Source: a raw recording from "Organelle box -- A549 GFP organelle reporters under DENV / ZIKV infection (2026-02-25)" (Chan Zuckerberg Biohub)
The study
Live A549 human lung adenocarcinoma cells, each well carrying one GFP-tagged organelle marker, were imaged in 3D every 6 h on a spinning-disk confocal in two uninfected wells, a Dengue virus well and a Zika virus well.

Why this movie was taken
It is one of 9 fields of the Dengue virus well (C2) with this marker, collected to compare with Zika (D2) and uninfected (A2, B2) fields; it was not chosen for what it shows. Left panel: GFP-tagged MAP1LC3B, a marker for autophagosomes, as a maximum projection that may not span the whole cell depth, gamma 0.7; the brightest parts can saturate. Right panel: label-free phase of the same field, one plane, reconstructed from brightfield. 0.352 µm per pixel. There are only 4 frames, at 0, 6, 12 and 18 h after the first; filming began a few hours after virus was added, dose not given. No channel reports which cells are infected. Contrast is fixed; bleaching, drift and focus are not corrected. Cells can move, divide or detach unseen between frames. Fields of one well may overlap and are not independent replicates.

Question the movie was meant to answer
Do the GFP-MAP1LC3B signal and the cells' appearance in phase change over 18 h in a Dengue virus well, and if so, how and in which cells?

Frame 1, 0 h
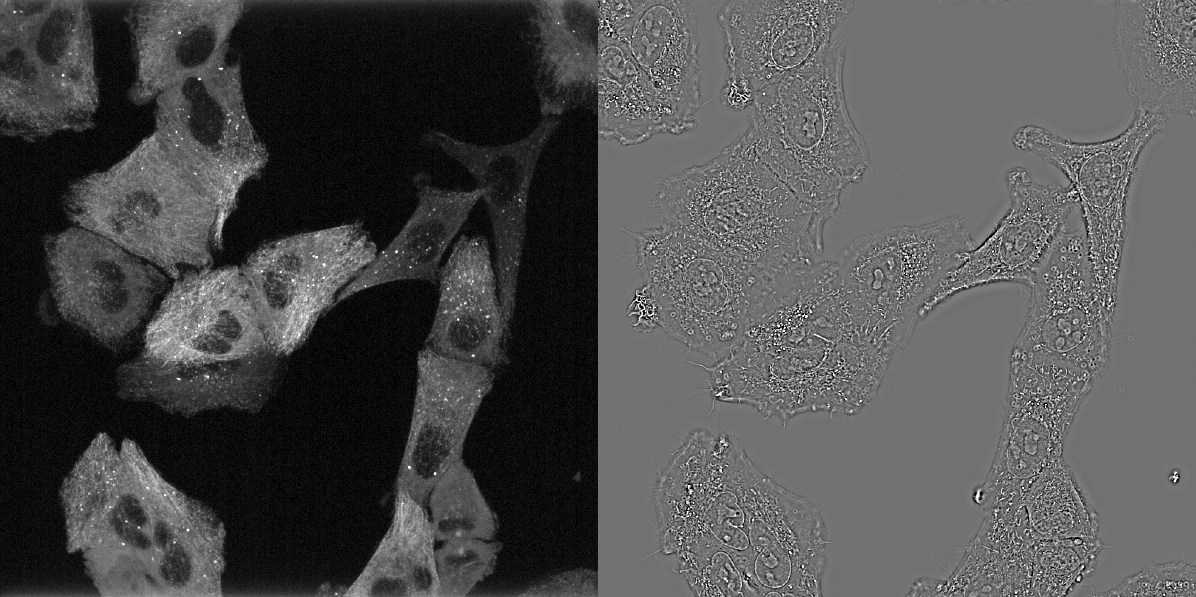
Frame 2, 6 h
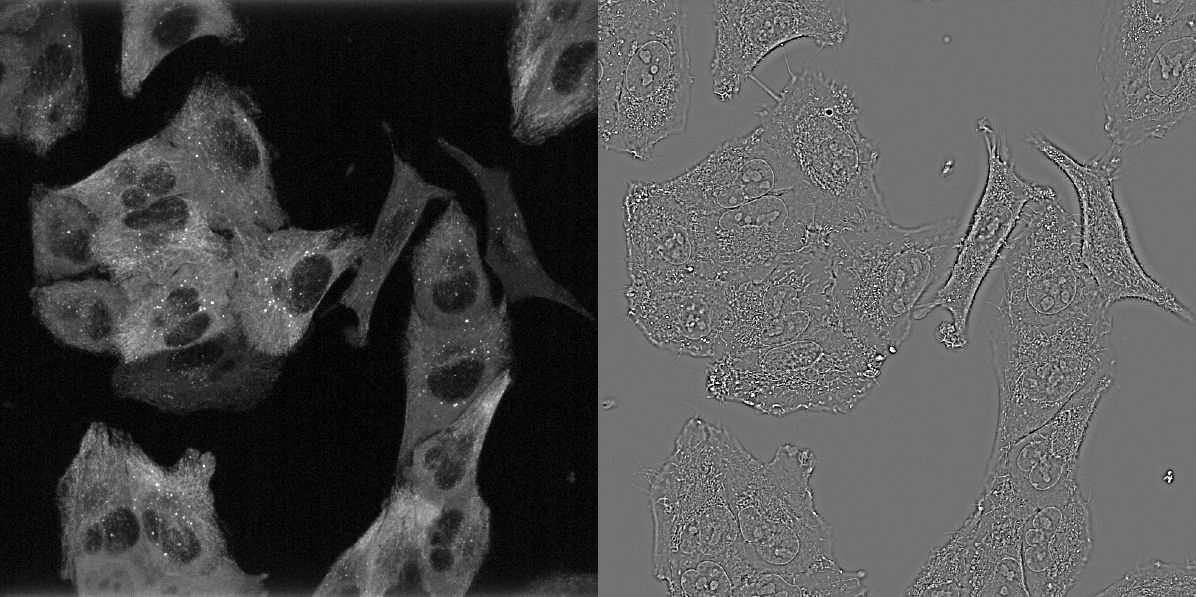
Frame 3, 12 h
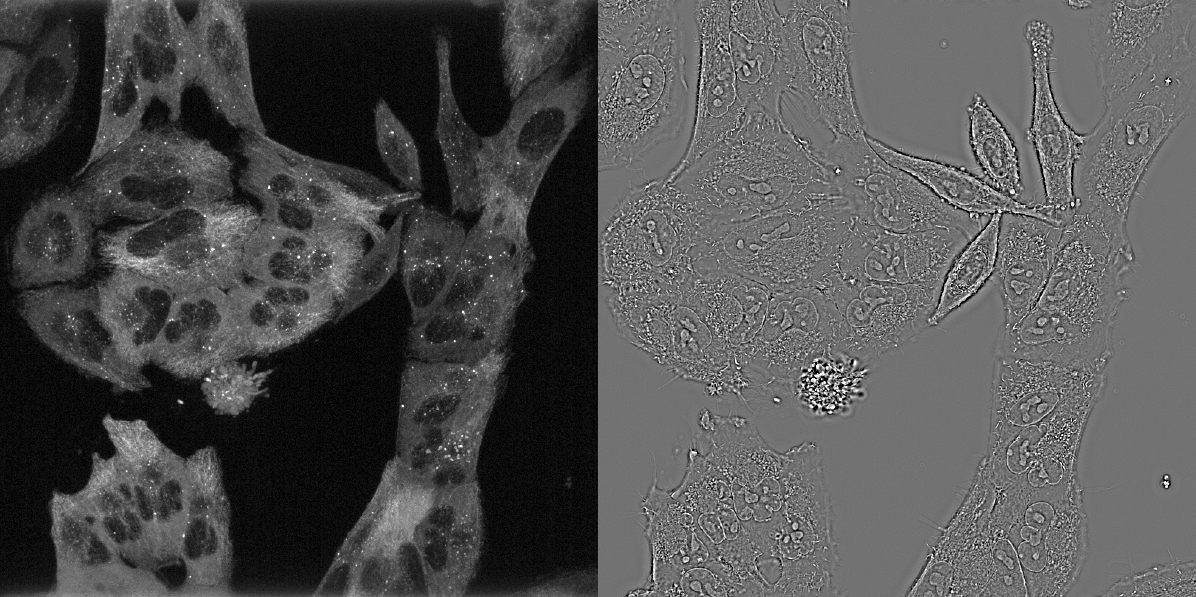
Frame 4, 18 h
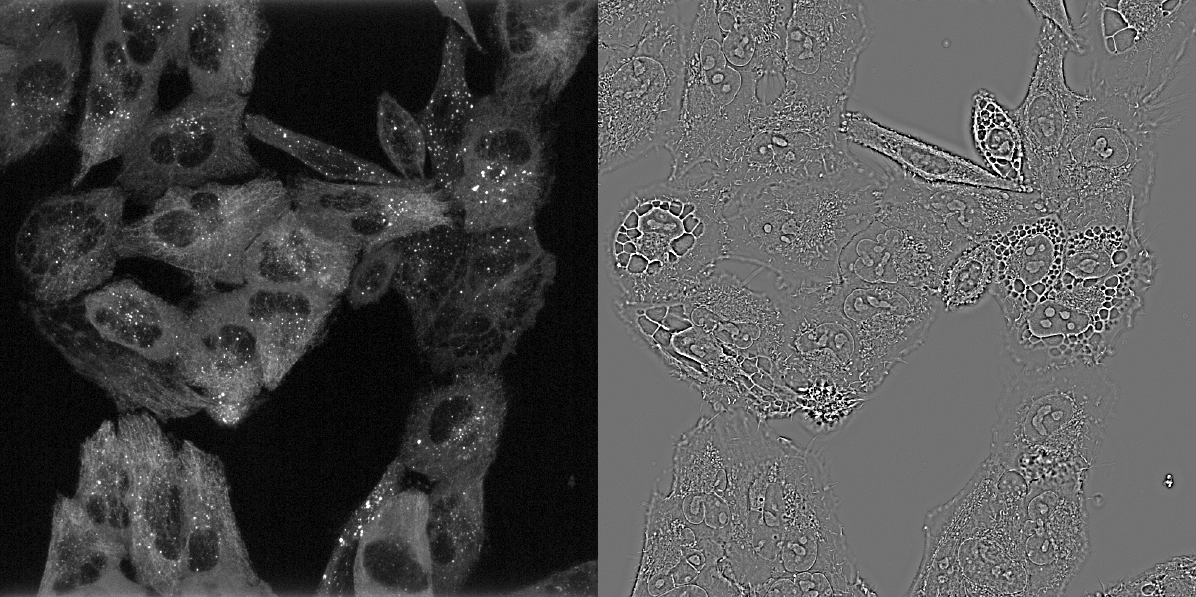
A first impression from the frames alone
A subset of attached cells fills with packed clear vacuoles within one 6 h interval, in several separate places. No cell is packed with vacuoles at 12 h. By 18 h about seven are, in separated groups, while their nuclei remain visible and the cells stay attached. This differs from the blebbing death seen at 12 h and resembles non-apoptotic vacuolating responses (paraptosis-like ER swelling, or methuosis-like endosomal swelling). Near-synchronous onset in separated cells beside flat, granular neighbours suggests a threshold event, possibly late in a first infection cycle. The notes report the vacuoles in a second field of this well but not in uninfected fields. Zika vacuolation is described elsewhere. Whether dengue does this in A549 cells is not shown here, and infection is not marked.

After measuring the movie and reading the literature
Some dengue-well cells fill with clear bubbles
Between 12 and 18 hours of filming, about seven or eight of roughly 30-35 cells in one dengue-well field filled with clear bubbles while staying attached; two of three dengue fields and neither of two separate uninfected areas show this, but nothing marks which cells were infected.

What is missing comes first: infection, ER, endosomes and death are not marked, only one Dengue well exists, and no inactivated-virus control was filmed. The cause and the origin of the vacuoles are therefore untested.

What is seen is clear. In this field no cell is packed with vacuoles at 12 h; at 18 h about seven or eight of roughly 30-35 are, in five separate places, still attached. The vacuoles are mostly 1.5-4 um across, up to about 8 um. Phase is one plane, so neither projection nor averaging made them; a reconstruction artefact is unlikely because neighbours are sharp and the larger vacuoles coincide with shadows in the separately recorded GFP panel. The 6 h spacing, however, can make a gradual or staggered onset look sudden and simultaneous.

Packed vacuoles occur in two of three Dengue fields: DENV_8 has one clear and one partial cell, DENV_7 none. Neither of two independent uninfected areas has them; the third uninfected folder overlaps the second. These numbers are too small for a test, and the fields of a well are not replicates. The one Zika field shows fewer, larger vacuoles round the nucleus from 12 h. A wall-network detector agrees only at its strictest threshold (3446 and 2679 pixels in DENV_3 and DENV_8 at 18 h, 0-104 in uninfected frames); at looser ones uninfected cells also score, and at the strict one it misses the Zika vacuoles at 18 h.

GFP-LC3 is lower inside the larger vacuoles, but the difference is nearly absent in the spindle cell and the second DENV_8 cell, and an earlier test found none in the main DENV_8 cell. No bright rings are visible, though this was not measured, and the projection may not span the cell and mixes in cytoplasm above and below. Giant autophagosomes are thus unlikely, not excluded. Swollen ER and swollen endosomes cannot be told apart.

I infer a virus-associated, paraptosis-like response (0.7), with ER origin at 0.5 and a well effect at 0.25. Zika is known to do this, and the Dengue protease time course in another cell line is compatible.

The record reports none of this. The nearest paper opened is the Zika review PMC6971992; the Zika paper it cites was not available. What remains new is the same appearance in a Dengue well of A549 cells, pending proof of infection: a new case of a known kind. NS3, ER-lumen, LAMP1 and dextran labels in the same cells, in replicate and UV-virus wells, would decide.

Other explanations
(1) Endosomal or macropinocytic swelling (methuosis-like or PIKfyve-type), an alternative origin that may also be virus-driven: clear vacuoles with visible nuclei fit equally; untested; 0.3. (2) Well-specific stress unrelated to infection (medium, evaporation, osmotic, light), an alternative cause: one Dengue well, so not excluded; the flat neighbours, DENV_7 and the Zika vacuoles speak against it weakly; 0.25. (3) Ordinary dying or rounding cells as the cause: such cells occur in uninfected fields but look unlike packed vacuoles in spread cells; 0.03. (4) Focus or reconstruction artefact: sharp neighbours and GFP shadows under the larger vacuoles argue against; 0.02. (5) Giant autophagosomes as the origin: no bright rings by eye, not measured, and the projection may not span the cell; 0.07. (6) Lipid droplets as the origin: dark polygonal lumens with bright walls are unlike the bright granules; no lipid stain; 0.04. (7) A threshold event: not established, since 6 h sampling alone can make onset look synchronous, and DENV_8 has a partial stage.

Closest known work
Nearest opened: PMC6971992 (passages), a review citing Monel et al. 2017 for massive ER-derived vacuoles and paraptosis-like death with Zika. Same: large clear cytoplasmic vacuoles, flavivirus. Differs: Zika, and ER origin shown there by electron microscopy. Left as new: the same appearance in a Dengue well of A549 cells, in a label-free time course with GFP-LC3, without proof of infection. Monel itself could not be opened with the id that I tried, so whether it tested Dengue is unchecked. PMC7508361 (opened in passages): Zika in human myoblasts, paraptosis-like vacuolation, no significant caspase 3/7 change. PMC9640912 (opened in passages): Dengue in live U2OS, ER expansion and timing; no passage on vacuoles returned. PMC3847886 (opened in passages): Dengue 2 in HepG2, ER stress and acidotropic-dye vacuoles read as autophagy. Not opened: PMC8121593 (abstract), Dengue exposure vacuolates blood monocytes; PMC9267113 (abstract), drug-induced methuosis in A549.

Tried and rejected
Closed-rim detectors missed most visible vacuoles. The ridge-network detector separates only at threshold 9 and was examined at three thresholds, so it supports the count by eye but does not replace it. Field-wide puncta density gave no rise in DENV_3 (50.7, 44.6, 47.0, 50.1 per 1000 um2), but it was never checked against puncta picked by hand, so it is not evidence of no change. Median GFP fell in DENV_3 (0.177 to 0.121) but also in uninfected1_4 (0.184 to 0.148), so it is not read as a virus effect. From 12 to 18 h GFP ratios were 0.53, 0.48, 0.86 and 0.23 in boxes over vacuolated cells and 0.89, 0.91, 0.75 and 2.16 in comparison boxes; boxes were placed by hand, cells move (the lower-left box may be a different, dimmer cell), and vacuoles displace cytoplasm, so marker loss is not claimed. My first version said that the lumens exclude GFP in general and gave 0.8 for a virus cause; both are narrowed. DENV_2 could not be opened.

